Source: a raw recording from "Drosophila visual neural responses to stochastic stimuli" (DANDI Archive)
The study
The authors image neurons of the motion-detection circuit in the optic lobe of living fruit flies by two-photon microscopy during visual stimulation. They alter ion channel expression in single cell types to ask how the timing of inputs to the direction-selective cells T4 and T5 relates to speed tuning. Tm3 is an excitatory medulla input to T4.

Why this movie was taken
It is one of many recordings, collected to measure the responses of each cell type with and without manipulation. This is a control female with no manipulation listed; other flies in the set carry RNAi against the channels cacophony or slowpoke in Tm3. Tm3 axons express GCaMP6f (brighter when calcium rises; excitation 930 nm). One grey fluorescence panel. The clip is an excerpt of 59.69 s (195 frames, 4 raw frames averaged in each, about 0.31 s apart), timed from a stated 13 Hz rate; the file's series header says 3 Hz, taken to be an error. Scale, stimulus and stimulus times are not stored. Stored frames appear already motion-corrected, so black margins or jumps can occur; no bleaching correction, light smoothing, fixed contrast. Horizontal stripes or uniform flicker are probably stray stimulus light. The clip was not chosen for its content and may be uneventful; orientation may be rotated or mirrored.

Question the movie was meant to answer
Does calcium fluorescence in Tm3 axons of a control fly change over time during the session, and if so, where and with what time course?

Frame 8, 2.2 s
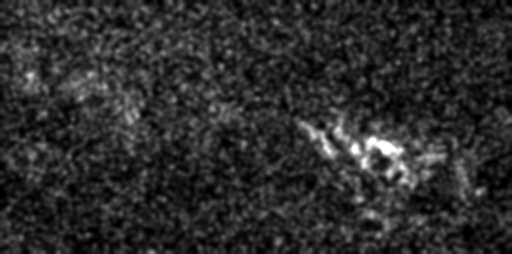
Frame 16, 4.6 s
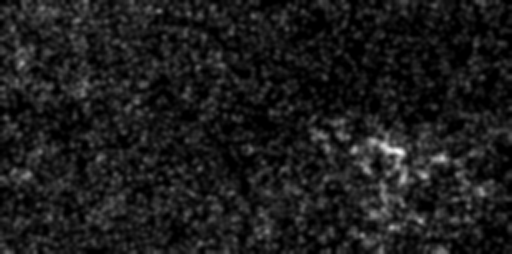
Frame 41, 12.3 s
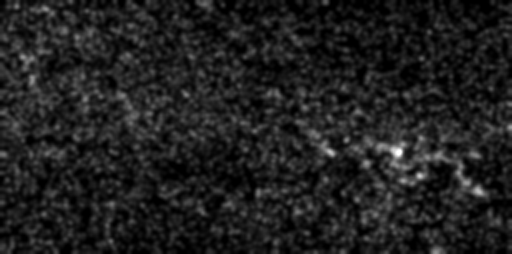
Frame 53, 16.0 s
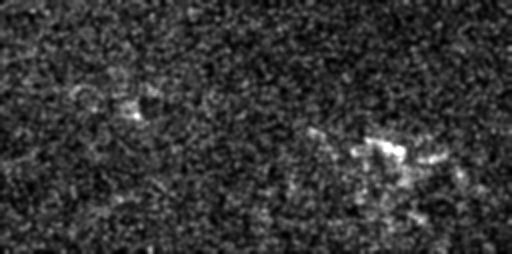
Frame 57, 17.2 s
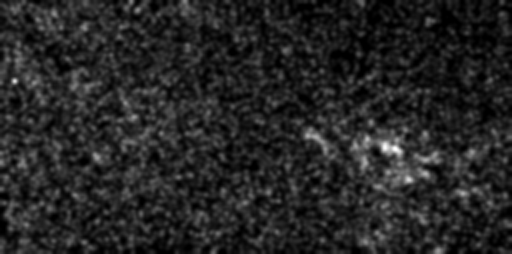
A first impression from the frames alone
Tm3 calcium signal follows individual fluctuations of stray display light, about one frame later. Seen: within active periods the core row rises and falls after the background does (background up by 25.5 s, row clipped at 25.8 s; background halves by 32.9 s after the row's 32.6 s peak; background falls by 54.5 s, row by 54.8 s). The notes record a best match at a one-frame delay with correlation about 0.5, higher than for mismatched active periods. Established: Tm3 is an ON cell and GCaMP6f lags calcium. Inference: the terminals may carry the moment-to-moment brightness of a stochastic stimulus, so a temporal filter could be recovered from stray light even though stimulus times are not stored. Additive stray light and focus shifts weaken single examples.

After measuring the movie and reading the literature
Fly Tm3 axons follow a flickering display's brightness
In five of six flies examined, calcium in Tm3 nerve terminals rose and fell with flicker seen as stray light in the picture, within about a third of a second, which is what these light-driven cells are expected to do.

What cannot be tested comes first: no stimulus file exists, unaveraged frames are unavailable, and the source paper could not be opened. That the background is the display is therefore an inference, and nothing finer than 0.31 s can be measured.

Tm3 cells signal light increments to the motion detector T4 (established). If the fly watches random flicker, their terminals should brighten with it, smoothed by the cell and GCaMP6f. In this movie the dark background alternates between about 5 s of strong fluctuation and about 5 s of quiet, dipping below as well as rising above its quiet level, as a flickering display alternating with grey would.

The terminals follow it. With light and subtraction taken from separate dark pixels, the net axon signal correlates with light at 0.58 in the same frame and 0.56 one frame later. With stricter removal of displaced frames it is 0.62 and 0.56; none of 265 mismatched pairings of periods does as well, and earlier light still matters once same-frame and next-frame light are accounted for (partial r 0.52). The one-frame correlation is positive in 6 of 6 flicker periods, sits on the axons, and survives removal of the common time course. In the grey gaps it vanishes at 0 and +1, though values of 0.31-0.34 at +4 and +5 are unexplained.

Two corrections. The delay lies between zero and one frame, perhaps 0.1-0.15 s by a rough simulation; frame averaging sets that blur. The third named example lies in displaced frames and is discarded, leaving 2 of 3.

Five of six flies follow the light: three controls, one slowpoke and one cacophony knockdown, with 27 of 29 periods positive. Support is weak in that cacophony fly: axon light leaks into its background and strict margin removal leaves 9 of 265 mismatches as good. The other cacophony fly does not follow (19 of 44), although an added synthetic response would have been seen. Nothing follows about the channels. Other evidence against a simple reading: after dark frames the main-movie signal stays above its grey level, one control barely separates bright from dark, and future light carries some prediction (0.18 here, 0.47 in 15982484), part of it shared envelope.

The result is expected. The dataset is titled as responses to stochastic stimuli. Filters from stochastic flicker at about 13 Hz, with bleed-through recognised and subtracted, are published for neighbouring Mi1 (PMC6823504), and Tm3 is described as a fast band-pass input (PMC7069908). What is left is practical: stray light may substitute for missing stimulus times. Real, most likely read correctly, low novelty.

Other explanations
1. Additive stray light in axon pixels. For: lag 0 correlation. Against: subtracted with independent pixels of the same lines; partial r at lag +1 is 0.52 given same-frame light; localised to axons. About 0.03.
2. Axon light leaking into the background regressor. For: clear in 15982623 (grey-gap r 0.88 at lag 0), slight in 15982484 (0.23). Against in main: 0.06, and leakage would be symmetric in lag. About 0.02; explains some lag 0 elsewhere.
3. Movement. For: the third example lies in displaced frames; 29 of 195 main frames have wide margins. Against: exclusion does not weaken the result; motion vs previous-frame light r = -0.09, vs axon signal -0.19; 15982484 and 15982430 have no such frames. Axial shifts cannot be measured in one plane. About 0.02.
4. Shared on/off envelope. For: it adds to raw values. Against: 0.61/0.53 after removal; 0 of 265 mismatches. About 0.01.
5. Averaging, excerpting or motion correction. Averaging four frames and smoothing blur timing and make the apparent lag 0 to +1 frame, and motion correction makes displaced frames; neither creates correlation specific to a period. The excerpt limits the sample to six periods.

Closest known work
Nearest, opened (passages): PMC6823504, two-photon imaging of Drosophila Mi1 at ~13 Hz during full-field stochastic binary flicker (60-120 Hz), filters recovered from slow frames; in line scans 'mild bleed-through from the visual stimulus was subtracted'. Same: stochastic luminance, ~13 Hz, filters, bleed-through recognised. Differs: Mi1, voltage and glutamate indicators, known stimulus; bleed-through removed, not used as a stimulus record.
PMC7069908 (passages): review placing Tm3 among fast band-pass T4 inputs by calcium imaging, citing Arenz 2017 (not opened).
PMC13211874 (passages): ternary-noise temporal filters of Mi1 (fast ON, slow OFF), C2, C3; not Tm3.
PMC10673857 (passages): Tm3 calcium responses to expanding UV discs; not stochastic.
PMC8371135 (passages): white-noise fields of T5 inputs; Tm3 only named as T4 input.
Left as new: only the use of stray light in place of missing stimulus times in this archive.

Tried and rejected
- First pass, windows 2-3 frames later and dark rows only from the upper field: weaker (0.42/0.41, p 0.04). Replaced by earlier windows and whole-field row-wise dark pixels, a choice made after seeing the data.
- 'Cell-free tissue' band as control: itself correlated (0.19/0.24 in main; up to 0.68 at lag 0 in 15982623), probably out-of-focus axons or leakage. Replaced by pixel maps and darker half.
- Permutation p = 0.003 in a check is the floor of 300 shuffles that can include the true pairing; replaced by all complete mismatches.
- Margin rule in a check missed a lasting dark band in 15982623; with it excluded, support there weakens.
- Genotype comparison rejected: one or two flies each, 0.31 s frames, unequal leakage.
- Power in 15982238: an added light-following signal of 0.25 SD gave 0.27/0.25, so one that size would show.
- Example at 54.2-54.8 s rejected. One registration attempt failed on a software error and was redone.
- Fine kernel not attempted: unaveraged frames unavailable.

